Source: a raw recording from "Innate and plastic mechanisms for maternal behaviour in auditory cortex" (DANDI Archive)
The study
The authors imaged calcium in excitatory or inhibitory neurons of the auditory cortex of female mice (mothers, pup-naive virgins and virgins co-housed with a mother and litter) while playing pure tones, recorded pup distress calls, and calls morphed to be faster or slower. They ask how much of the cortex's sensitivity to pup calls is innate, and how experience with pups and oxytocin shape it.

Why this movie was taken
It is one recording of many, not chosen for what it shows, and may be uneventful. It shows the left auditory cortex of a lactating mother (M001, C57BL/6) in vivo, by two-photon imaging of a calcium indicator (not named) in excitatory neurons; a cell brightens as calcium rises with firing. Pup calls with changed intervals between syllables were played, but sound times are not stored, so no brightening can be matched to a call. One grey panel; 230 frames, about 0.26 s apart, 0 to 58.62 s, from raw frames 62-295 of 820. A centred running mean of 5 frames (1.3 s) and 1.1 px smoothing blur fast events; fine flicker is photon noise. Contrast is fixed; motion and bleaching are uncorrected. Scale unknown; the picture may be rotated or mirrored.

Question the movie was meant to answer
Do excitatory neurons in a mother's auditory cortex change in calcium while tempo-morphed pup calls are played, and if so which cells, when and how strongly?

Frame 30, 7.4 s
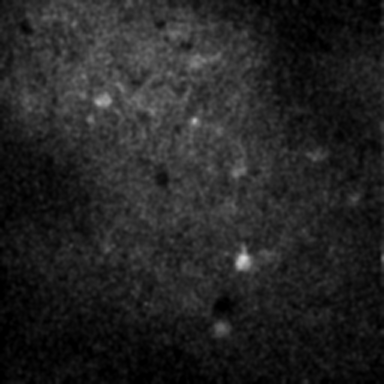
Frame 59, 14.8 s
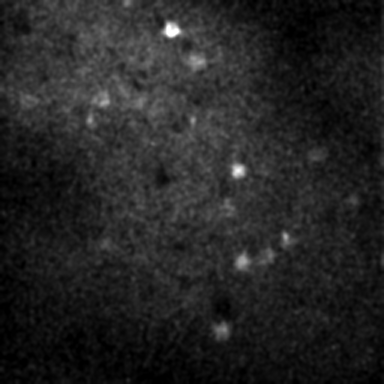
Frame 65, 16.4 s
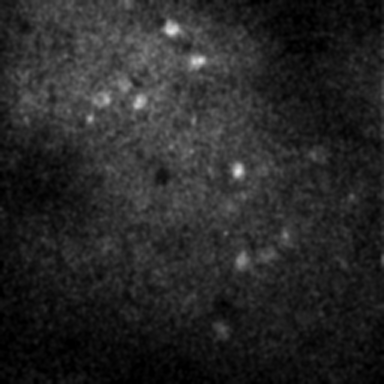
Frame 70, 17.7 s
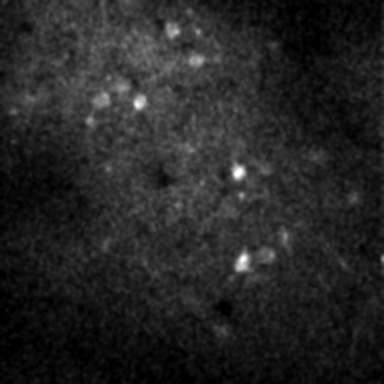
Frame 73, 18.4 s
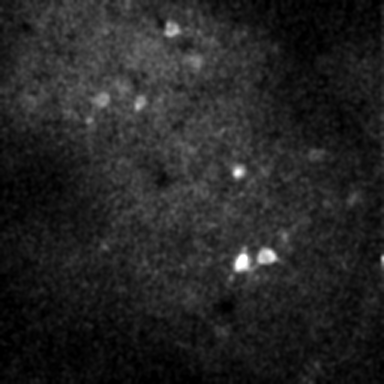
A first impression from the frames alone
Two distant puncta flash together three times, after almost 50 s of shared silence. Frames: both sites are bright together at about 4.4, 55.0 and 57.3 s, with no clear flash of one alone. No nearby soma follows them: the ring-shaped cell stays unchanged at 4.4 and 55 s. The summary gives r = 0.95. Inference: they are probably two branches or boutons of one neuron outside the plane, or two processes driven by one input. The long silence followed by two flashes within 3 s suggests a rare, clustered drive, which could be a particular call or a state change. At the end the site beside the ring-shaped cell seems to dim faster, so clearance may differ between the two branches.

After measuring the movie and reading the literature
Two distant specks are probably one hidden neuron
Two tiny bright spots far apart in a mother mouse's hearing cortex lit up together in all three flashes seen in one minute, and probably belong to one neuron whose cell body is outside the imaged slice, though no link between them could be seen.

What cannot be shown comes first. No z-stack exists to trace the two specks, sound times are not stored, and 590 of 820 raw frames are outside this clip. No process joining the specks is visible: the strip between them is ordinary in flash 1, dark in flash 2 and bright only in flash 3, when a cell body on that line is active. One shared neuron is therefore an inference.

What is seen is solid. Two specks 65 px apart brighten together in 3 of 3 flashes, at about 4.5, 55 and 57.5 s, which are 2 separate episodes. Their correlation is 0.95, 0.94 after dropping any one flash, and none of 211 circular shifts exceeds 0.32. Only 1 of 148 comparable pairs in the movie is above 0.8. Between frames 31 and 208 neither rises above 3 SD. The picture moves by less than a pixel and overall brightness is unrelated. The 5-frame mean cannot create joint flashes at distant places, but it hides brief ones: a one-frame solo event would need 60% (P1) or 95% (P2) of flash height to be noticed. Fixed contrast clips one speck in 14 frames; unclipped flank pixels still give r = 0.90.

The simplest biology is a neuron lying out of the plane and cut twice by it. Calcium rises throughout a pyramidal cell's branches when it fires strongly: traced layer 5 branches correlate at 0.92 on average (PMC6974354), and tuft branches of one auditory layer 2/3 cell usually behave alike (PMC9233502). I put one parent at about 80%. Two neurons sharing a rare input remain at about 15%; a third site is weakly active in all three flashes, and the height ratio of the specks varies.

The repeat is thinner than it first looked. A comparable pair survives in 1 of 5 movies, a pure-tone recording of the same mouse (registered r 0.947; neurite-like shapes), from a single episode whose fine detail partly follows motion. The EV06 pair drops below its chance limit after registration.

Two of the first reader's further ideas fail or stay open. Faster dimming at one speck is not consistent between flashes. A call-specific or state-driven cause is untested. The source paper could not be opened, and the record is silent. The finding is an ordinary case of a known kind; such specks should be grouped rather than counted as separate cells.

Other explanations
1. Two neurons sharing a rare strong input: about 15%. For: sound was playing; a third site is weakly active in all three flashes; no link is visible; the flank ratio varies. Against: of 32 sites only these two are strongly active in every flash.
2. Chance coincidence: about 1%. 0 of 211 shifts reach r 0.9.
3. Motion, focus or display artefact: about 2%. Small shifts and flat frame mean; clipping does not create the correlation (flank r 0.90).
4. In-plane soma as parent: about 2%. C2 has large events near frames 43, 68 and 110 and the ring cell near 110 and 152-158, all without puncta.
5. A particular call or state change behind the long gap and double flash: untested, no sound times, 2 episodes.
6. Branch-specific clearance: not supported.

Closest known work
Nearest: PMC6974354 (opened; eLife 2019). Same: separated branches of one neuron flash together, mean r 0.92 over 25 fields from 14 neurons, with rare branch-specific events. Differs: V1, sparse labelling, traced, 120 Hz; here untraced, 3.9 Hz, auditory cortex of a mother. Nothing is left as new except place and animal.
PMC9233502 (opened): tuft branches of one L2/3 neuron in mouse auditory cortex typically behave alike, with occasional local events; differs in tracing and fear conditioning.
PMC12121936 (opened): one structure may appear as distant separate ROIs; uses r 0.8 as a threshold for grouping; hippocampal axons.
PMC5614559 (opened): thalamic boutons in auditory cortex, background for an axonal reading.
PMC7459331 (opened): sparse bursting auditory cells for learned sounds; relevant only to the untestable call-specific idea.

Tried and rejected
My first draft counted 2 of 5 repeats and described the line between the spots as slightly bright; registration removed the EV06 pair, and separating the flashes showed the brightness comes only from flash 3, when C2 is active. Undoing the 5-frame mean to find a lag: too noisy. Matching the three M001 fields: best normalised correlation 0.32, no match. First batch detection failed or was cut short, rerun in a check. Lower-r pairs in other movies were neither registered nor inspected one by one; the 370-px pair in rec_15980688 (r 0.807) is below its 0.83 limit.

